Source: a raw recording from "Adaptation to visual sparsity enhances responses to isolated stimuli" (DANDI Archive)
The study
The authors image genetically targeted neurons of the motion-vision pathways in the optic lobe of living, head-fixed Drosophila by two-photon microscopy while the fly views light and dark patterns, and ask whether these neurons adapt to stimulus sparsity, that is, whether contrast changes are rare and isolated or dense.

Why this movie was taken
It is one of many recordings covering several ON- and OFF-pathway cell types, and was not chosen for what it shows; it may be uneventful. Tm2 neurons (OFF-pathway medulla cells) express GCaMP6f (brighter = more calcium) in a female, 2-7 days old (w+; R28D05AD, UAS-GC6f; R82F12DBD/+). One optic-lobe plane. Top: fluorescence. Bottom: change from each pixel's median in this clip (grey none, white brighter, black dimmer). First minute (0-59.69 s) of a 15 min recording; 195 frames, each averaging 4 raw frames, about 0.31 s apart at the stated 13 frames/s (the file also gives a conflicting rate of 3). Which stimuli were shown, and when, is not recorded; nor is the scale. Background was subtracted and the images smoothed; bleaching is uncorrected. Speckle is photon noise; paired black and white edges may be tissue motion; faint stripes may be stray stimulus light. The view may be rotated or mirrored.

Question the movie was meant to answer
Does calcium in Tm2 neurons change during visual stimulation, and if so when, where and in which direction?

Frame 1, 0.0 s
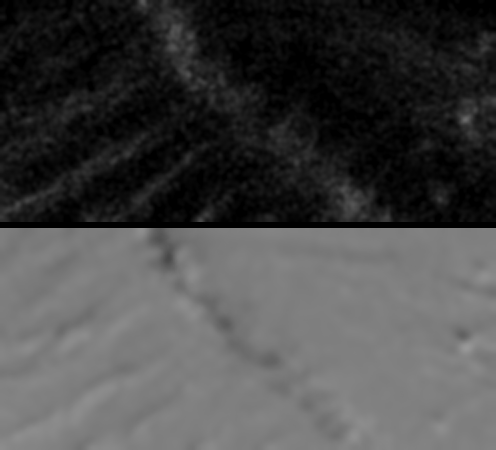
Tm2 neurons carry the OFF signal through the fly's medulla, roughly one per visual column. In earlier work, light makes photoreceptors release histamine, which inhibits the lamina cell L2. Darkening relieves that inhibition, so L2 depolarizes and excites Tm2 through acetylcholine. Tm2 then depolarizes, calcium enters through voltage-gated channels, and its terminals in the outer lobula excite T5, the first direction-selective OFF cells. GCaMP6f follows this calcium with a lag of tenths of a second, so a brief dimming should give a short flash. The experiment asks whether that response depends on how sparse the contrast changes are.

Here the Tm2 processes form a beaded band, probably a synaptic layer of neighbouring columns, with thin, roughly parallel neurites running toward it from one side, probably the columnar axons. Fainter neurites also lie beyond the band on its other side. Tm2 terminals end in the outer lobula, reaching just into its second layer (PMC6338461), so neurites on both sides favour a deep medulla layer whose axons travel on toward the lobula, though this plane does not settle it.

The cells start at low calcium: the band is only faintly fluorescent, and much of it lies slightly below its own median for the clip. Light edges beside the dark line, and similar pairs along the neurites, suggest the tissue is also slightly displaced, so the dimness is not yet proof of lower calcium. No cell is clearly active.

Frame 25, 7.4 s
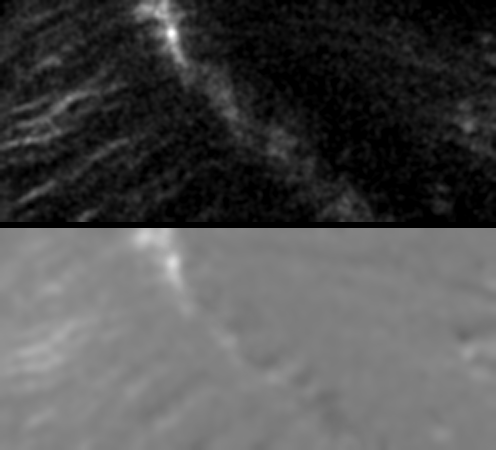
Tm2 calcium rises in one group of columns, holds for more than three seconds, falls, then rises in another. From 0.3 s the arbors toward one end begin to brighten, by 2-3 s they stand about 1.5 times above their median, and they hold near that level through 4.0 s together with nearby neurites, while the other end barely changes. By 4.9 s most of the band is back near its median. At 7.4 s the opposite end becomes the brightest part, along with neurites on that side, while the first end stays dim. Because neighbouring columns view neighbouring points in space, this probably reflects darkening in different parts of the visual field, relayed by L2.

One neurite can be followed bending into the band, which supports these being columnar axons, with calcium rising in both axon and arbor. Tm2 responses are typically transient in earlier work, so this long, smooth elevation suggests a drive that persisted in those columns' view, or repeated dimming too fast to resolve.

Paired edges from 5.2 to 7.1 s mark displacement, and drift in depth could contribute. Still, broad brightening in steadily placed arbors, at opposite ends in turn, favours real calcium signals.

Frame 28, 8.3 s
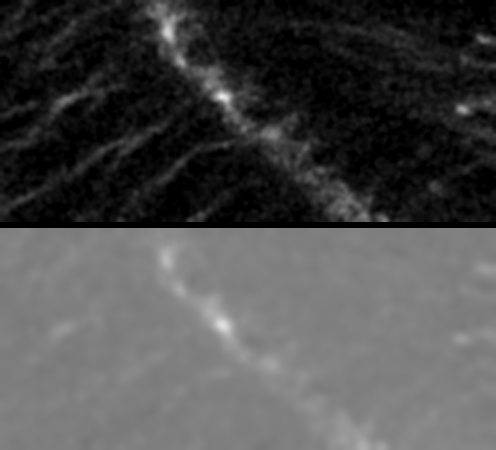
Tm2 calcium surges along the whole band and then falls within about a second, the strongest and clearest response so far. The end already elevated at 7.4 s was probably its leading part. By 7.7 s calcium is high in every visible arbor, highest from that end to the middle, and the axons brighten too. At 8.0 s these arbors are falling while the opposite end peaks; by 8.3 s that end has dropped as well, leaving a modest residue.

This order suggests a dark edge crossing the columns' receptive fields, each L2 input exciting its Tm2 partner in turn. A wide dimming with unequal delays could look similar, and the stimulus is unknown. The quick fall fits the transient OFF responses known for Tm2, with GCaMP6f's own decay stretching the tail.

The tissue looks blurred at 7.4 s and sharper at 7.7 s, so refocusing may inflate the rise. The arbors stay recognisable as they dim, so the fall, and the late peak at the opposite end, are probably calcium.

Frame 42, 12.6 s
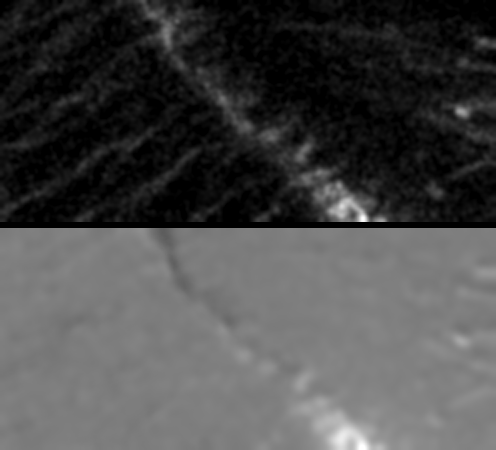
Tm2 calcium returns to rest, then rises again in one local group of columns. By 8.9 s the arbors are near their median, completing the fall from the surge, so these cells show a transient and no sustained plateau. They show no clear response until 12.0 s, although paired edges at 9.8, 10.5 and 12.0 s mark tissue shifts that could hide small ones.

At 12.6 s, calcium jumps within about 0.6 s in the arbors at the end farthest from those still brightest at 8.3 s, with a weaker rise in one arbor farther in. The other half stays at or slightly below its median. Refocusing after the blur at 12.0 s cannot easily explain this, because the same arbors were recognisable but dim at 11.1 s and no matching dark edge accompanies the rise.

L2 has probably relayed a darkening confined to the patch of visual field these columns view, or one just starting to spread. The axons brighten little, so the calcium entry seen here is mainly in the arbors.

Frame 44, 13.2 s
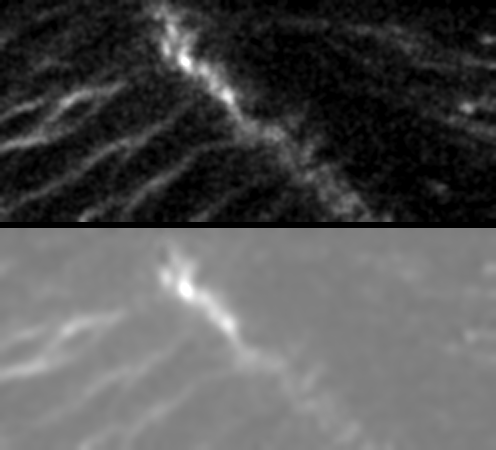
Tm2 calcium sweeps from column to column along the band, in the opposite order to the surge at 7.4-8.3 s. The arbors that led at 12.6 s, which had peaked last in that surge, are joined at 12.9 s by nearly all the others except those at the far end, where the surge began. By 13.2 s the far end is brightest, while the leading arbors have fallen most of the way back. They stay recognisable as they dim, so loss of focus is an unlikely cause.

Probably a dark edge crossed the columns' receptive fields in the other direction over about 0.6 s, exciting each Tm2 in turn through its own L2. Fixed unequal delays between columns, a possible reading of the first surge, cannot give both orders, although spread between cells cannot be excluded. I will call this order forward and the earlier one reversed.

The axons follow the same sequence: those near the middle are brightest at 12.9 s, those toward the far end at 13.2 s. The response at 12.6 s was thus just beginning to spread, and axonal calcium rises as well as arbor calcium.

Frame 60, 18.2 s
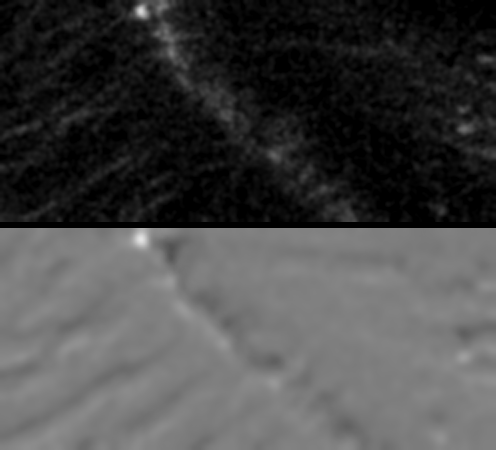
Tm2 calcium drops from the second sweep to rest and stays there. By 14.2 s only arbors between the middle and the far end are slightly raised, and by 14.8 s nearly all are at their median. Probably L2 drive has ended, voltage-gated calcium entry has stopped, and pumps and exchangers clear what remains. With no plateau again, the cells appear to signal the darkening rather than hold a record of it.

From 14.8 to 17.2 s, single axons brighten weakly and briefly without matching arbors; motion through the thin focal plane could explain this. The faint dip along the band at 16.6 s is likewise too small to call inhibition.

At 18.2 s paired edges along arbors and axons show the tissue has shifted. The bright spot at the far end lies in tissue newly carried into view, so it is not evidence of a calcium rise. No third sweep appears about five seconds after the second, so the two opposite sweeps are not the start of a series at that interval.

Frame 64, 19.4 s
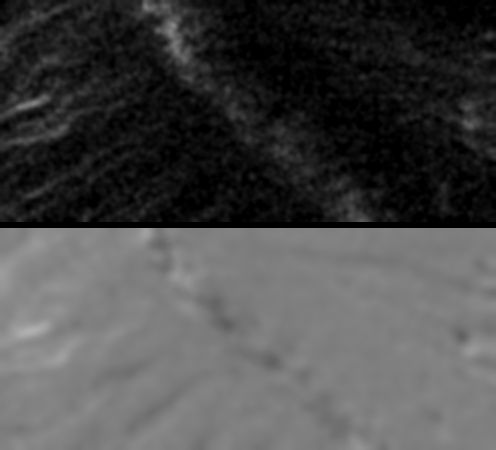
Tm2 arbors stay at rest, and the only hint of renewed activity comes at the end, in a few axons. At 18.8 s the band lies at or slightly below its median as the tissue returns close to its usual position. The bright spot at the far end fades over the same steps, which supports the earlier view that motion carried it into the plane.

At 19.4 s two axon segments well away from the band, on the far-end side, brighten abruptly, and their surroundings lighten a little without equally strong dark edges. This could be the start of a calcium rise in those columns, perhaps driven by a local darkening through L2. However, the arbors show mostly patchy light and dark edges, so the tissue has shifted again and may have brought these axons into focus. A calcium response should persist or spread into arbors over the next frames; for now it is unproven.

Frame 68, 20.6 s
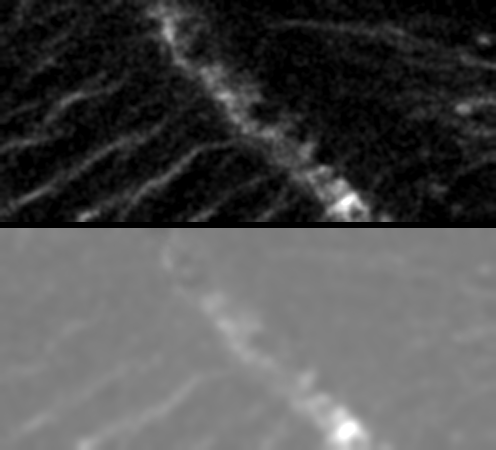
Tm2 calcium sweeps along the band a third time, in the reversed order of the first surge. At 19.7 s the far-end arbors, which led that surge but peaked last in the second sweep, are brightest, with calcium also high through the middle, while the end that led at 12.6 s has barely risen. By 20.0 s that end peaks as the far end drops; by 20.6 s the far end is near its median, the middle is fading and the last-recruited arbors remain highest. Axons on the far-end side fade first too, so the faint axonal rise at 19.4 s was probably the beginning of this response.

Sharper focus after 19.4 s may inflate the onset, but the late rise and staggered fall occur among arbors that stay recognisable.

The reversed order returns about 12 s after its first appearance, with a forward sweep between, so fixed unequal delays between columns become still less likely. More likely, dark edges cross the receptive fields in alternating directions, with L2 exciting each Tm2 in turn. Tm2 thus responds to either order, as expected of cells upstream of T5's direction selectivity.

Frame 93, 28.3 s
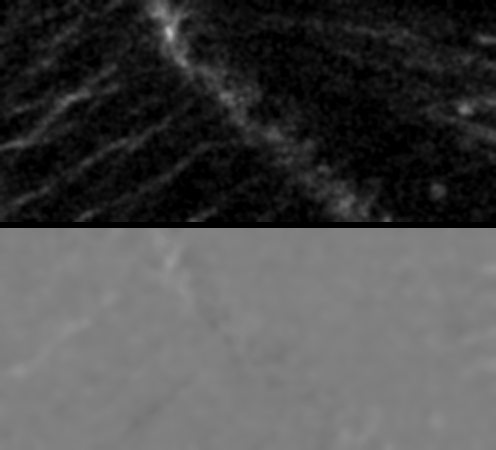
Tm2 calcium falls to rest, then rises again in a fourth sweep, running in the forward order about 12 s after the second. By 21.8 s nearly all arbors are at their median, so the reversed sweep also leaves no plateau. The paired edges at 22.8 s and blur at 23.1 s mark displacement, not a response. At 24.6 s calcium is high only in the outermost arbors that led at 12.6 s, while the rest of the band sits at or slightly below its median. By 24.9 s it is high through the middle while the far end is still low, and at 25.2 s the far end and its axons peak as the leaders lose more than half of their rise. By 25.8 s all arbors are only moderately raised, by 27.1 s most are back near rest, and at 28.3 s only slight residues remain.

Probably a dark edge again crossed the columns in the forward direction, in about half a second, each L2 exciting its Tm2. The peak passes along the band without a gap, which makes two separate dimmings unlikely. The arbors keep their position through the sweep, and no refocusing could pass the peak from one group to the next.

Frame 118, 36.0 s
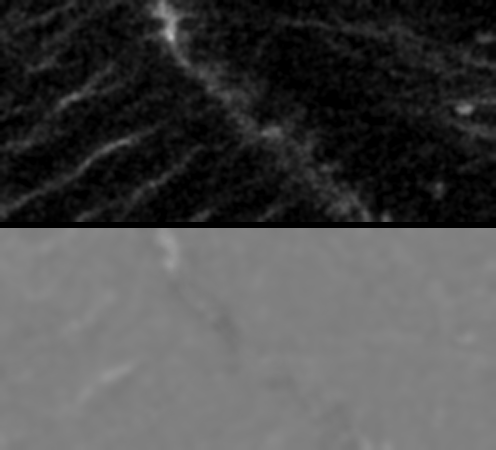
Tm2 calcium makes a fifth sweep, in the reversed order, then falls to rest without a plateau. Strong paired edges at 29.5 s mark displacement, and by 30.8 s the arbors are back in place at or slightly below their median. At 32.0 s calcium is high in the arbors from the far end to the middle and in many axons, one of them bending into the band, while the arbors that lead forward sweeps stay near their median. By 32.3 s those arbors hold by far the most calcium and the far end has dropped. At 32.6 s they have lost most of it, and by 33.5 s only traces remain.

Probably a dark edge crossed these receptive fields from the far end, L2 exciting each Tm2 in turn, about 12 s after the previous reversed sweep. A confined darkening does not fit, because the response reaches the whole band within one time step. The arbors are recognisable before and after, so refocusing is unlikely.

At 34.5 s a few arbors between the middle and the far end rise by about 70 percent for a single step without displacement. This may be a weak local input, but the fainter brightening of single axons and arbors up to 36.0 s is too weak to call a response.

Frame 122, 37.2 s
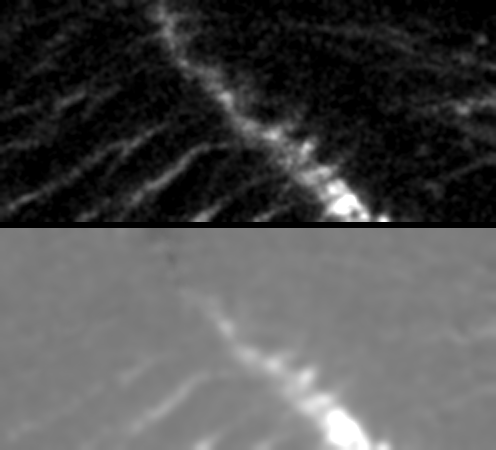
Tm2 calcium surges a sixth time, and the response appears to be starting in the same columns that led at 12.6 and 24.6 s. The far-end arbors, slightly raised at 36.0 s, are back at their median by 36.3 s, so that brightening was not an early part of this response. At 36.9 s only the outermost edge of the leading end and one middle arbor are slightly raised. By 37.2 s calcium is very high in the leading arbors and grades down through the middle, while the far end stays at or slightly below its median. The axon bending into the band and its neighbours nearer the leading end brighten too.

Probably a dark edge is again entering these columns' receptive fields in the forward direction, with L2 exciting each Tm2 in turn. A wide dimming, weaker toward the far end, would look alike so far; a sweep predicts that the far end rises next as the leaders fall. The arbors were recognisable beforehand and no matching dark edges appear, so refocusing cannot explain most of the jump.

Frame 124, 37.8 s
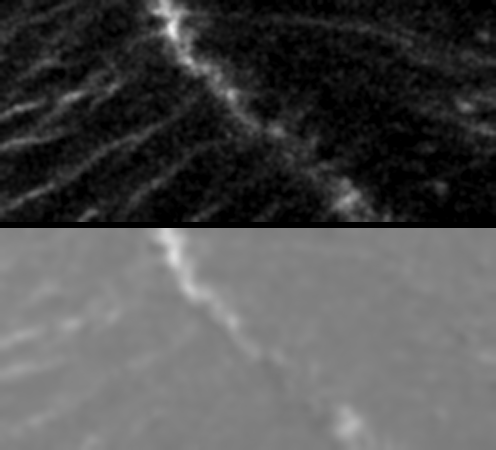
Tm2 calcium completes its sixth response as a full forward sweep, with the far end rising as the leaders fall, as the previous note predicted. By 37.5 s the leading arbors have lost most of their calcium and the peak has moved to arbors between the middle and the far end. By 37.8 s those are fading, the middle is near its median, and the far end is brightest. The axons follow: the one bending into the band fades while those farther along stay raised.

This order makes a single wide dimming, merely weaker toward the far end, unlikely. Probably a dark edge crossed the receptive fields in the forward direction, exciting each Tm2 through its own L2, within about half a second, much as in the earlier forward sweeps.

One group of leading arbors stays modestly raised while its neighbours are at rest. It held the most calcium at 37.2 s, so this is probably slow clearance and indicator decay, though a second weak local input is possible.

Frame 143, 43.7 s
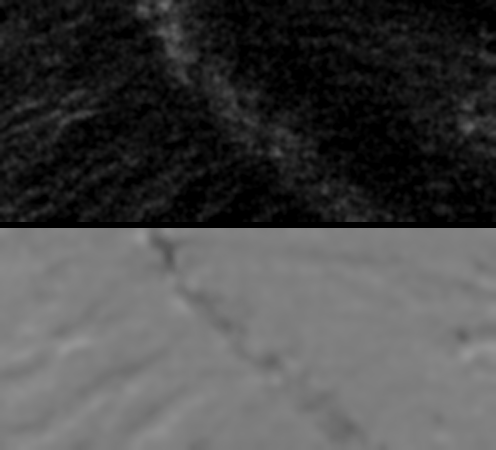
Tm2 calcium clears after the sixth sweep, and the columns then rest without a plateau. By 38.8 s the axons and the lingering group of leading arbors are back near their median, which favours slow clearance there over a second input. Only the far end, recruited last, stays slightly raised, and it too is at rest by 39.7 s. L2 drive has probably ended, leaving pumps and exchangers to remove the calcium.

Between 40.9 and 41.5 s a few of the leading arbors rise weakly, by up to half of their median, and at 41.8 s only the outermost far-end arbors are faintly raised; both are back at or slightly below their median by 42.8 s. No sweep passes between them, since the middle stays at rest throughout, so these are not the ends of a crossing. Weak local dimmings or small movements are possible, and I would not count them as a seventh response.

At 43.7 s paired edges and blurred axons mark displacement and probably defocus, so the band's dimness is not evidence of inhibition.

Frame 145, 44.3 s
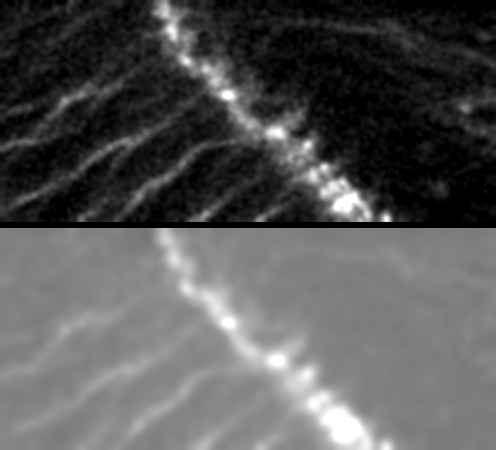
Tm2 calcium sweeps along the band a seventh time, in the reversed direction. At 44.0 s calcium is very high at the far end and grades down to the middle, while the arbors that lead forward sweeps stay at or slightly below their median. By 44.3 s those arbors hold the most calcium and the far end is fading. Axons on the far-end side dim too, as those nearest the last-recruited arbors brighten.

Sharper focus after 43.7 s may inflate the onset, but cannot easily move the peak between recognisable arbors. Probably a dark edge crossed the receptive fields, each L2 exciting its Tm2 in turn.

The 44.0 s pattern closely matches 32.0 s, and the same order was seen at 7.7 and 19.7 s. Reversed and forward sweeps have thus alternated through the movie, each recurring about every 12 s, with about five seconds from a reversed sweep to the next forward one and seven back again. This regular alternation favours a repeating visual stimulus over spontaneous activity.

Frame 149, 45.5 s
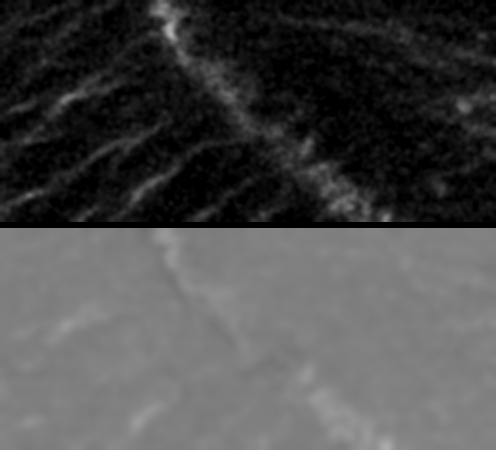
Tm2 calcium falls from the seventh sweep back nearly to rest, most of the drop coming early. Between 44.3 and 44.6 s the arbors lose much of their signal along the whole band, including the former leaders that peaked last. Those former leaders stay highest through 44.9 s, as the reversed order predicts, and by 45.5 s hold only a modest residue.

Probably L2 excitation ended, Tm2's voltage-gated calcium channels closed, and buffers, pumps and exchangers cleared the calcium, with GCaMP6f's unbinding stretching the tail. No plateau follows a sweep in either direction, so these cells again signal the darkening transiently.

Clearance does not strictly follow recruitment: at 45.2 s the far-end arbors are still slightly raised while part of the middle is at its median. Uneven peak calcium could explain this, but the paired edges at 45.5 s and softer arbors show displacement and perhaps defocus, so the last residues, including short axon segments, are not evidence of a new response.

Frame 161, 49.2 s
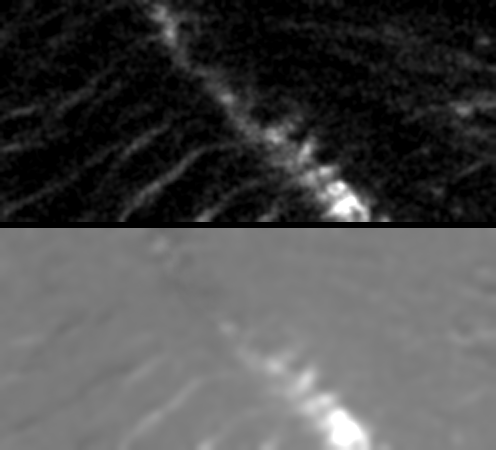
Tm2 calcium rises an eighth time, starting in the columns that lead the forward sweeps. These arbors lose their last residue by 46.8 s and are still near their median at 48.6 s. By 49.2 s calcium is very high there and grades down through the middle, while the far end stays near its median. The axon bending into the band and those nearer the leaders brighten too. Sharper focus may inflate the rise, but no matching dark edges accompany it.

The onset comes about 12 s after the sixth response, as the alternating schedule predicts. This makes a stimulus-locked origin more likely than spontaneous activity. Probably a dark edge is again entering these receptive fields, with L2 exciting Tm2; the far end should peak next.

At 46.8-47.4 s a local group of arbors between the middle and the far end brightens, nearly doubling at 47.1 s, before falling back. The weaker local rise at 34.5 s followed a reversed response by a similar delay. The tissue is in place here and shifts strongly only at 48.0 s, so a weak local calcium rise is more likely than motion.

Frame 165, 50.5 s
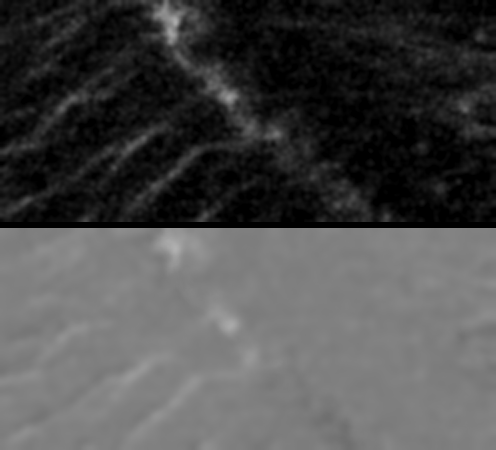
Tm2 calcium completes its eighth response as a forward sweep, with the far end following the leaders as predicted. By 49.5 s the leading arbors have lost much of their calcium, while arbors from the middle to the far end surge and their axons brighten strongly. The peak shifts within one time step, so the intermediate order of columns is not resolved. Probably a dark edge crossed these receptive fields, each L2 exciting its Tm2; the reappearance of this order on schedule strengthens the case for a stimulus-locked origin.

Calcium then clears in roughly the order of recruitment: by 50.5 s the former leaders are at or slightly below their median, while the far end and a patch nearer the middle stay modestly raised. The same leading group lingers at 49.8 s, as after the sixth sweep, which favours slower clearance from a high peak over a second input. Several axons, including the one bending into the band, remain raised at 50.5 s, perhaps because axons clear calcium more slowly, though small focus shifts could contribute.

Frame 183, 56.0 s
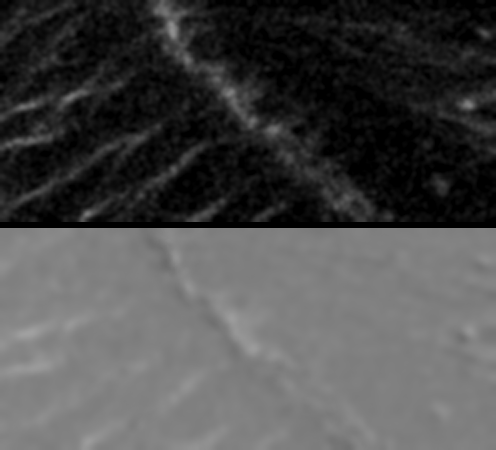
Tm2 calcium finishes clearing after the eighth sweep, then rises briefly in one local group of columns. By 51.4 s the far-end arbors are at or slightly below their median, leaving a small middle residue and a weak spot among the arbors that lead forward sweeps. From 51.7 s axons on the far-end side brighten, roughly doubling, and by 52.0-52.3 s the arbors toward the far end have nearly doubled too, while the rest of the band stays near rest. By 53.2 s nearly all of it has gone.

The shared axon and arbor rise, while the tissue holds its place, favours calcium entry over motion; a displacement at 52.6 s comes only afterwards. Probably a darkening limited to these columns' view reached them through L2. This falls outside the 12 s alternation, so the stimulus may include local dimmings; spontaneous activity is also possible.

The cells then rest through 55.1 s, apart from one weakly raised axon. At 56.0 s a reversed sweep is due and far-end-side axons are raised, as at 19.4 s. However, paired edges along the band show displacement, so its onset is unproven.

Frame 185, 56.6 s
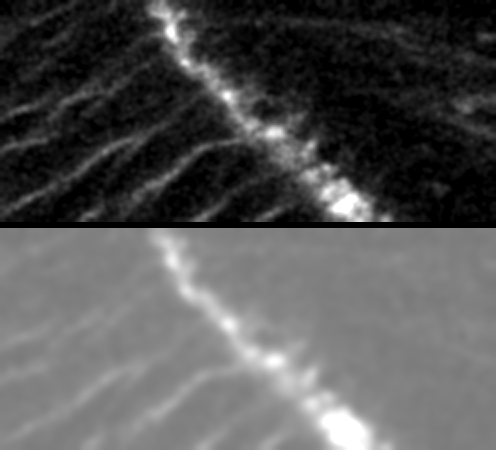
Tm2 calcium sweeps along the band a ninth time, in the reversed direction and on schedule, about 12 s after the seventh response. At 56.3 s calcium is very high from the far end to the middle, while the arbors that lead forward sweeps stay near their median. By 56.6 s those arbors hold the most calcium and the far end has lost much of its signal, though it remains raised. Far-end-side axons fade quickly, the bending axon stays raised and those nearest the last-recruited arbors brighten, so the axonal rise at 56.0 s was probably the start of this response.

Sharper focus may inflate the onset, but a peak moving between recognisable arbors needs changing calcium. Probably a dark edge crossed the receptive fields, each L2 exciting its Tm2 in turn. A fifth reversed response at this spacing favours a stimulus-locked origin over spontaneous activity and makes the 52.3 s rise, outside the alternation, more unusual.

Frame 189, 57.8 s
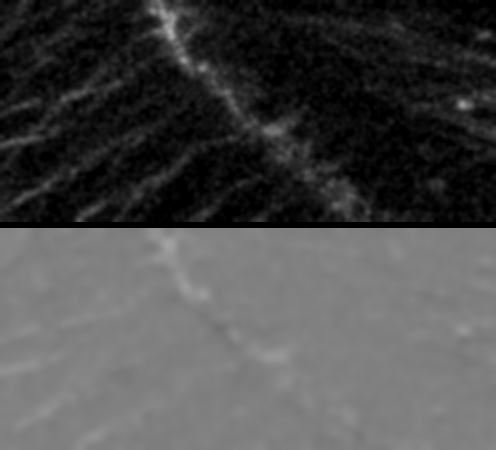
Tm2 calcium drains out of the columns after the ninth sweep, again leaving no plateau. The fall is steepest at first: between 56.6 and 56.9 s the former leading arbors lose much of their very high signal and the rest of the band dims with them. Those arbors still hold the most at 56.9 s, fitting their late recruitment, but by 57.8 s they are near their median. Probably L2 excitation has ended and Tm2's calcium channels have closed, leaving buffers, pumps and exchangers to clear the calcium, with GCaMP6f stretching the tail.

The last weak signals are at the far end, recruited first, and in a small middle patch, so clearance does not simply follow recruitment, as at 45.2 s. Some far-end-side axons also stay faintly raised, and brighten slightly again at 56.9 s. Slower local clearance is possible, but a thin dark edge along the band at 57.8 s shows slight displacement, so these residues are not evidence of a new input.

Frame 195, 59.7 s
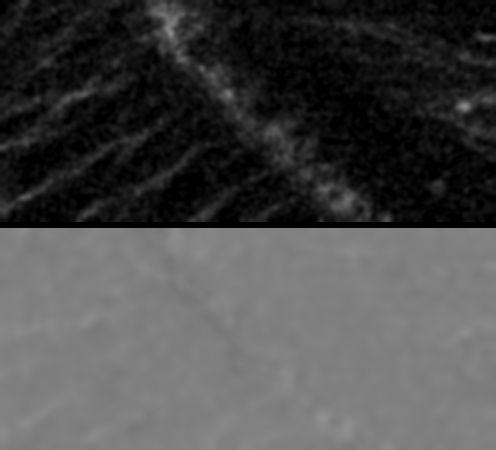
Tm2 calcium settles at rest after the ninth sweep and stays there, with no plateau and no new sweep. The far-end and middle residues fade by 58.2-58.8 s, and the axons show only small, unsustained changes. Probably L2 drive has ended and pumps and exchangers have cleared the last of the calcium. Rest is expected here, since the next forward sweep would fall at about 61 s, after the clip ends.

At 59.4 s the far-end arbors brighten slightly for a single step while arbors next to them dip, and both are near their median by 59.7 s. Similar far-end hints followed the reversed responses near 32 and 44 s, again about 3 s later, so a weak local darkening is possible. However, this one is brief and no larger than shifts caused by motion, so I would not count it as a response. The faint dark line along the band at 59.7 s likewise fits slight displacement better than inhibition.

